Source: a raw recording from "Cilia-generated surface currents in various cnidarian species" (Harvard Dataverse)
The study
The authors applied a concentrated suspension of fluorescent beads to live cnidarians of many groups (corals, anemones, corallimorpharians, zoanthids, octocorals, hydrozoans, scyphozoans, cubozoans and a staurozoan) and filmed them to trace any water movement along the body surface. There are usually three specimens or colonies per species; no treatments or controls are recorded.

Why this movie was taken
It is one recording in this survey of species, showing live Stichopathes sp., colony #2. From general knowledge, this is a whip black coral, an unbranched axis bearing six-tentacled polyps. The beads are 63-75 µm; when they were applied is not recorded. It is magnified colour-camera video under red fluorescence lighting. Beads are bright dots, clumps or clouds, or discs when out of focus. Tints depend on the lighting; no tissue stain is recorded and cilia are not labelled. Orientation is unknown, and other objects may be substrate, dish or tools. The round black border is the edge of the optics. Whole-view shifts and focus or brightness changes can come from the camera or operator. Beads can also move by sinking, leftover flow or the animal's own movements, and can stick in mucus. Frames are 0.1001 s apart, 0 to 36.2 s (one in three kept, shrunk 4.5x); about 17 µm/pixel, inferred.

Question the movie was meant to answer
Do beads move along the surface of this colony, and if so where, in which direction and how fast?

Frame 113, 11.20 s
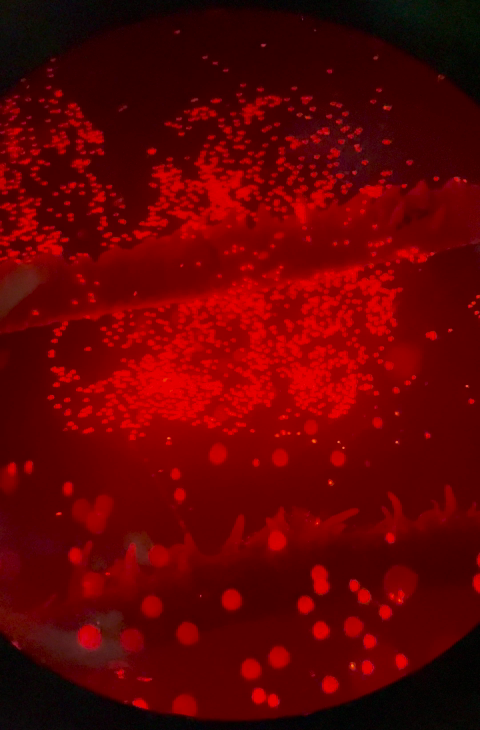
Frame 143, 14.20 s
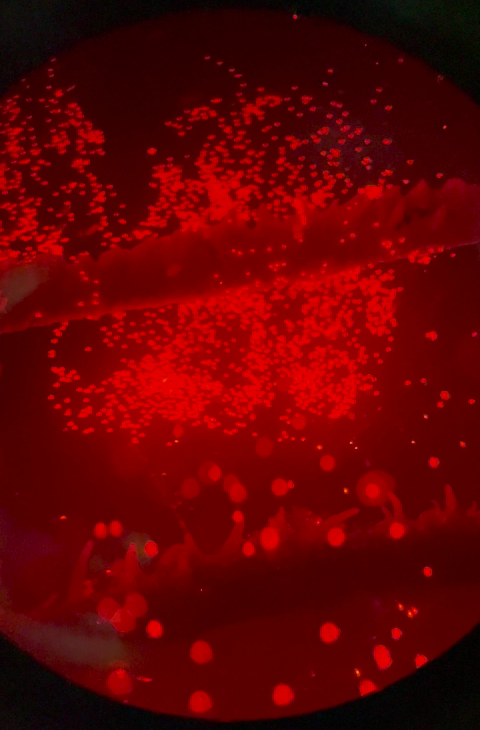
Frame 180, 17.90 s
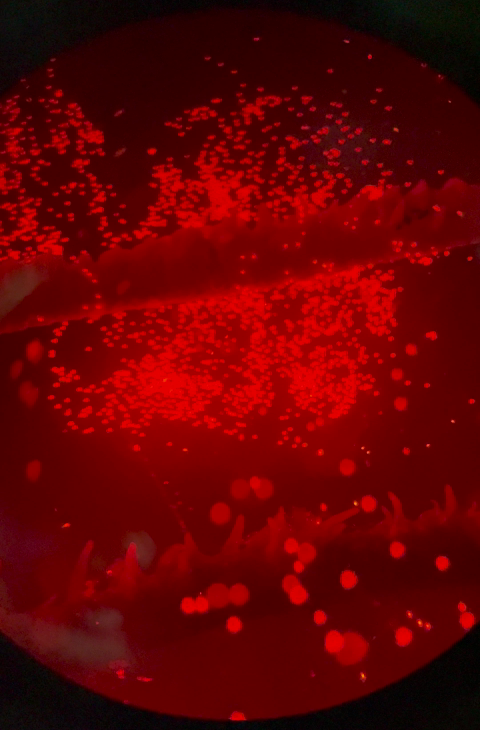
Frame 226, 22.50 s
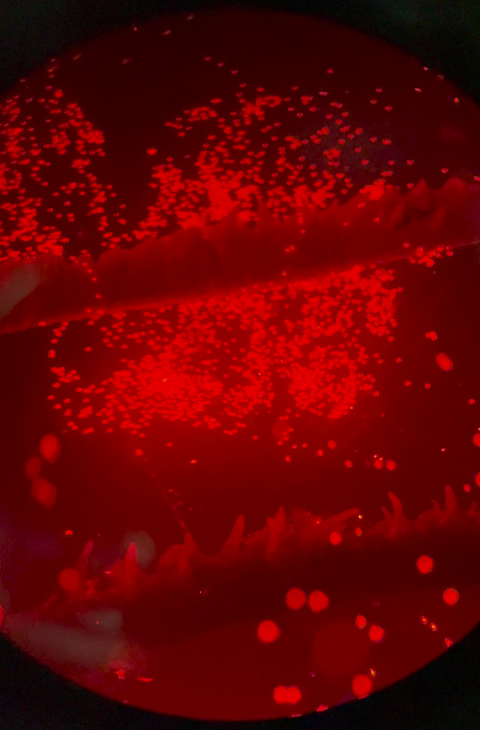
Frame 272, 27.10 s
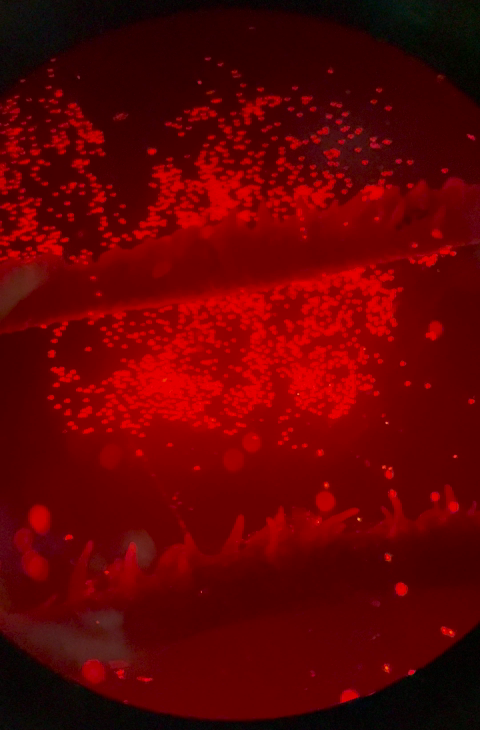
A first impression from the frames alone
Slow, sharp particles bend toward the second length's tentacles, unlike blurred beads. Seen in the close-ups: a bright speck first moves obliquely downstream, then its path steepens toward the long tentacle and nearly stops beside the tip from about 20 s. A pair of fine specks first travels mainly along the axis, then from about 25 s moves mostly toward another tentacle's tip and reaches it by 34-36 s. Other specks and small beads nearby keep an oblique heading. The notes left transport on this length open because blurred beads crossed without turning; these few sharp particles may be the only ones low enough to sample its near-surface flow. Ciliary inflow, deflection around the whip, sinking or a changing residual current could each bend the paths. This rests on two tracks.

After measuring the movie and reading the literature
Drifting beads turn with the surrounding water current
A few sharp, slow particles do curve toward two black-coral tentacles, but most tracked particles elsewhere in the view (22 of 26) turn the same way, so a changing background current is the likelier reason for most of the bend, although its cause was not tested.

What cannot be tested comes first: this is one projected view with no depth calibration and no ciliary-arrest control, so the cause of the bend is inferred. Projection matters, because a speck that looks beside a tentacle may lie above or below it. Camera drift cannot produce the bend, and the tracks use single frames rather than averages.

The three specks are real. S1 swings from 26 to 76 degrees between 9 and 21 s, then barely moves for some 8 s about 10 pixels below the long tentacle's tip. A pair swings from about 5 to 85 degrees and appears at a second tip at 34-36 s. The claim that neighbours keep an oblique heading fails: 10 of 14 tracks passing within 45 pixels of marked tips turn downward and none turn the other way.

Nor is turning special to tentacles. Of 26 tracks farther away and off the first whip, 22 turn downward, none the other way, and 24 lose rightward speed; at the top of the view 9 of 10 turn and 10 of 10 lose it. Downward speed does not rise consistently (4 of 10 top tracks), so what is shared is the decay of rightward drift.

S1 and the pair turn faster, about 5 degrees/s against about 2 far away, and end 19-35 degrees beyond the far heading; the pair first lags. One shared curve therefore does not fit. Slow particles should turn more as rightward motion vanishes, and 5 of 5 speed-matched slow specks also turn, median 3.5 degrees/s. Two of those are near polyps I had not marked; the remaining three give 2.0, 3.5 and 5.2, and two of them are below the whip, turning away from it. This weakens attraction but does not exclude it. Two specks below the whip turned the opposite way earlier, as an eddy or weak convergence would.

Stalling is not capture by itself. In colony #3, 12 of 22 sharp beads stall, 10 of them more than 15 pixels from a marked tip. S2 passes 7.3 pixels from S1's resting place without stopping. In colony #1, 44 of 57 sharp tracks turn less than 20 degrees.

PMC13111671, the source paper, already reports stalk currents branching toward Stichopathes tentacles, and PMC13319206 measured ciliary flow in the genus with an inhibitor control. Inflow is expected, but these specks do not demonstrate it. No new biology remains. I rate this as real tracks, mostly a shared-current effect (about 75%), of low interest.

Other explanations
(a) Ciliary inflow to tentacles: ~15% as the main cause. For: turning faster than the far field; published ciliary flow in the genus. Against: slow specks below the whip turn at similar rates away from it (3.5, 5.2 deg/s); S2 is not held; S1 stops beside, not on, the tip. S1's slowness compared with the published 341 um/s mean is weak evidence only, because depth is unknown.
(b) Passive slowing or deflection by whip and tentacles: a likely contributor (~30%, not exclusive). For: S1 slows within ~10 px of the tip. Against: the turn starts tens of pixels away.
(c) Sinking alone: ~10%. Far particles share the turn; settled clouds stay put in the image; blurred-disc area shrank in only 9 of 26, so no simple approach to focus.
(d) Contact with mucus, floor or hidden tissue: ~70% for S1's stop, not its turn; depth unmeasured.
(e) Camera drift: excluded.
(f) Convergence or eddy around the whip: W1 68 -> 9 deg and W2 73 -> -25 deg, up to -1.0 px/s toward the whip at 19-25 s, both later reverting. Two tracks; cannot be decided.

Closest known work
Nearest: PMC13111671 (opened, passages): same dataset and same proposed direction, stalk flow branching to tentacles. Differs: a general pattern; no single specks or changing background in the passages read.
PMC13319206 (opened, passages): Stichopathes sp. cilia on tentacles, 341 um/s mean near-surface speed, flow toward the mouth then laterally toward tentacles, vortices 0.53 mm, with a ciliary inhibitor. Differs: resolved microscale flow, not sparse beads.
What is left as new: nothing biological; only the caution that a background current turns tracks in this clip.
Not opened (search abstracts): PMC7200650 (Porites ciliary vortices), PMC10038146 (gorgonian polyps slow flow), PMC8694431 (passive particle contact).

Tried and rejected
The first follower swapped the two specks of the pair at 18-25 s; redone with a tighter search, whose values are used. The tip-passage table merged S2 with S1 (track 413): its apparent slowing is not used, and S2's distance was re-measured. A check top bins before 12 s include settled, creeping beads and are not used; its rise in vy comes partly from different particles entering bins, since within tracks vy rose in only 4 of 10. Disc-size change as a depth test was inconclusive. Only four tips were marked in the main movie and eight in colony #3, so distances to other tissue may be smaller.

